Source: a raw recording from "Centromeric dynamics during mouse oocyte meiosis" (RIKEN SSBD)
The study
Confocal time-lapses of mouse oocytes, concerning SUMO, PIAS ligases, Sgo2 and PP2A at centromeres, and centromeric cohesion. The collection includes oocytes with or without Sgo2, expressing CENP-C alone or CENP-C fused to PIAS1 or its dominant-negative C350S form.

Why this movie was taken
It appears to belong to the CENP-C-alone, Sgo2+/+ set, probably a reference for the fusions and for Sgo2-/- oocytes; the record does not state this. Left: fluorescence, a maximum projection of 21 planes 1.2 µm apart, so depth is lost and overlapping signals merge. Green is mNeonGreen-CENP-C (targets kinetochores); magenta is H2B-mCherry (chromosomes). Right: transmitted light, middle plane only. Each panel is 30 µm across. There are only 3 frames, about 1.8 min apart (0 to 3.598 min), from one of two recordings in the session, probably consecutive parts. Time zero is the first frame; the meiotic stage then is not recorded. Whole-field jumps are probably microscope re-centring. Images are smoothed, gamma 0.8, with fixed contrast per channel; bleaching is uncorrected. The recording was not chosen for what it shows and may be uneventful.

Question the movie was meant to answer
How are the kinetochore and chromosome signals arranged in an Sgo2+/+ oocyte expressing CENP-C alone, and does anything change during this short excerpt?

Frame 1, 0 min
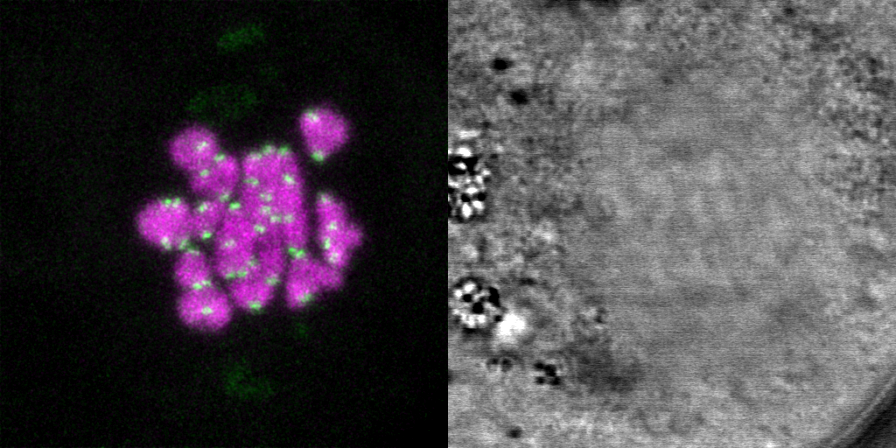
A mouse oocyte is in meiosis I, with its chromosomes condensed and held in a loose cluster. Normally 20 bivalents sit on the spindle. Each is a pair of homologues joined by crossovers and arm cohesin, with sister kinetochores acting together toward one pole. Separase then cleaves arm cohesin, while Sgo2 recruits PP2A, thought to keep centromeric Rec8 dephosphorylated and so protected, holding sisters together until meiosis II (PMC5612927). The wider study asks how SUMO ligases at the centromere affect this protection. This Sgo2+/+ oocyte, with CENP-C alone, is probably a reference.

The stage is prometaphase I. The chromosomes spread about 13 µm both along and across the presumed spindle axis, with no plate and at least one bivalent apart. The session's longer recording opens with the same arrangement, forms a plate only after about 2 h and parts homologues near 4 h. About 40 CENP-C foci are countable, as expected if each is one closely joined sister pair, two per bivalent. The outlying chromosome carries them at opposite ends. The large body on the opposite flank and the elongated one each carry four, so each is probably two overlapping bivalents. Transmitted light shows an organelle-poor spindle region. Faint CENP-C-channel patches flank the cluster, probably marking the poles. No segregation is evident.

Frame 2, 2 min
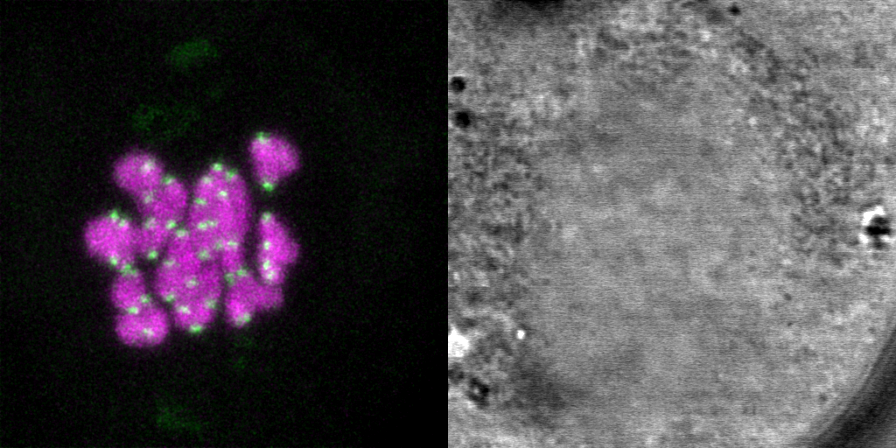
The oocyte is still holding its bivalents together while the spindle pulls on them individually. Most of the displacement is shared by the chromosomes, the faint polar patches and the cytoplasmic granules, so it is probably re-centring. With that removed, the outlying bivalent has lengthened rather than congressed: its CENP-C sites moved apart from about 2.5 to 3.1 µm in projection. The pole-facing site stayed in place relative to the other chromosomes, while the inner one advanced roughly 0.5 µm and sits on a drawn-out tip. The bivalent's chromatin is still about 6 µm from the centre of the chromosome mass, so it made no net step toward the equator.

A pull on the inner kinetochore toward the far pole, resisted by the homologue's attachment, would do this; tilting could too. The gap to the elongated chromosome body beside it shrank from about 3.0 to 2.2 µm, partly because that body's facing end shifted about 0.3 µm toward it. Central bivalents also shifted slightly, leaving a more tapered cluster. CENP-C sites stay at opposite ends of the clearer bivalents and no two chromosome sets form, so arm cohesion is apparently intact, consistent with prometaphase I.

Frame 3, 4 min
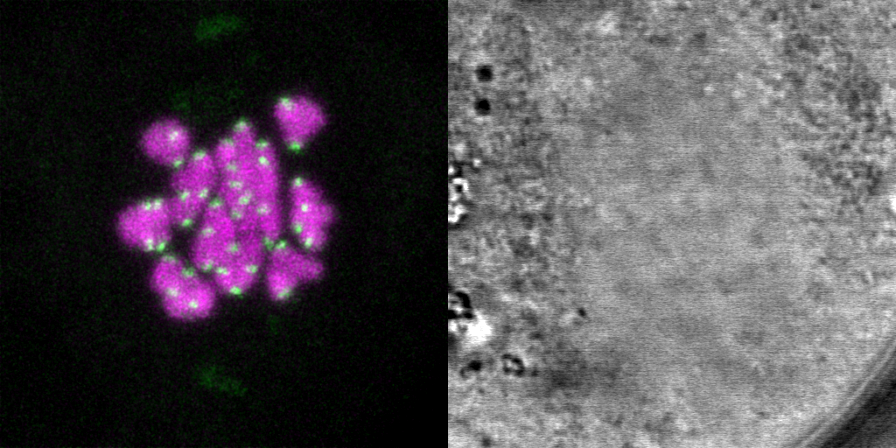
The oocyte still holds its chromosomes as bivalents, while individual ones keep shifting within the spindle. The faint patches stay about 24 µm apart and, with the chromosomes, turn by roughly 3 to 5°, probably a small spindle rotation on top of re-centring. The outlying bivalent keeps its place and its extension: its CENP-C sites are still about 3.1 µm apart, so the stretch or tilt persists, and its gap to the elongated body is about 2.4 µm.

Other bivalents shift by about 0.5 to 0.8 µm, in opposite directions along the spindle axis. In the centre, one kinetochore end moves roughly 0.7 µm poleward and its chromatin now projects as a separate lobe. A rounded bivalent on the same polar side moves poleward with both its CENP-C sites and opens a gap to its neighbour. On the other polar side, two neighbouring bivalents slide about 0.75 µm relative to each other along the axis and overlap more. Unequal kinetochore-microtubule pulling on each bivalent could cause this; tilting could contribute.

Paired CENP-C sites remain at opposite ends of the clearer bivalents, with no poleward separation of homologues. Cohesion therefore appears intact, but without anaphase this excerpt cannot test Sgo2's protection of centromeric cohesin.

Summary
In meiosis I, microtubules pull homologous kinetochores toward opposite poles while crossovers and arm cohesin resist, holding the bivalent together under tension. Known work shows that Sgo2-PP2A protects centromeric cohesin so sisters stay joined after homologues part (PMC5612927).

At 0 min, this oocyte held condensed chromosomes in a loose cluster. The clearer ones carried CENP-C at opposite ends, as expected of bi-oriented bivalents. The stage is prometaphase I: the session's longer recording opens with the same arrangement, forms a plate after about 2 h and reaches anaphase I near 4 h. By 2 min (1.8 min elapsed), the outlying bivalent had lengthened, its CENP-C sites spreading from about 2.5 to 3.1 µm, without its body moving toward the equator; increased pull or a tilt could explain this. By 4 min (3.6 min elapsed), it kept that spacing, while other bivalents shifted 0.5 to 0.8 µm in opposite directions: a central one projected poleward, a rounded one drew away from its neighbour and two at the edge overlapped more. Homologues never segregated; whole-field shifts were probably re-centring, with slight spindle rotation.

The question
The movie answers this partly. All three frames show CENP-C as compact foci on condensed H2B-labelled chromosomes, about 40 in number (39 to 45 by different counts). That matches 20 bivalents with two sister-kinetochore pairs each, most pairs appearing as one focus. On the clearer bivalents, the foci sit at opposite ends along the axis between the faint patches, consistent with homologues facing opposite poles. In the crowded centre, projection prevents confident pairing. Between 0 and 4 min, only small rearrangements occur: the outlying bivalent lengthens by 2 min, and central and edge bivalents regroup by 4 min. No segregation or cohesion loss is evident. The excerpt therefore describes a reference state, but cannot test Sgo2's protective function. Without Sgo2, bivalents still orient correctly and sisters fall apart only in anaphase I (PMC5612927), so the test needs anaphase I and meiosis II.

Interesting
1. Faint CENP-C-channel patches flank the chromosomes about 24 µm apart in every frame, with fainter ones nearer the cluster. In the session's longer recording they lie on either side of the later plate and the inner ones seem to join the outer into ring-like poles; an Sgo2-/- oocyte has similar polar patches. They therefore very probably mark the spindle poles, and fit acentriolar microtubule-organizing centres, which are sorted and clustered to the poles in mouse oocytes (PMC5797964). Whether the signal is the fusion protein or autofluorescence is unknown. Pericentrin labelling, plus an uninjected oocyte, would test this.

2. The chromosomes spread about 13 µm along the presumed spindle axis and as far across it, and no tight plate forms in 4 min. Incomplete congression is the better explanation: in the longer recording the narrow width of the chromosome mass falls by nearly half over about 2 h while its length barely changes. Spindle tilt may still contribute. Three-dimensional tracking with labelled microtubules would show how each bivalent gets there.

3. The resolved CENP-C doublets on the large body at the cluster flank, 0.65 to 0.9 µm apart, are probably not split sisters. The total count leaves little room for split pairs, and in the longer recording the two foci drift to between 1 and 2 µm apart, as expected of two overlapping bivalents. Close sister pairing is normal in mouse meiosis I, unlike in human oocytes (PMC4823989). Confidence is moderate. Measuring spacing within single foci in the original stacks, against Sgo2-/- and differently aged oocytes, would test this.

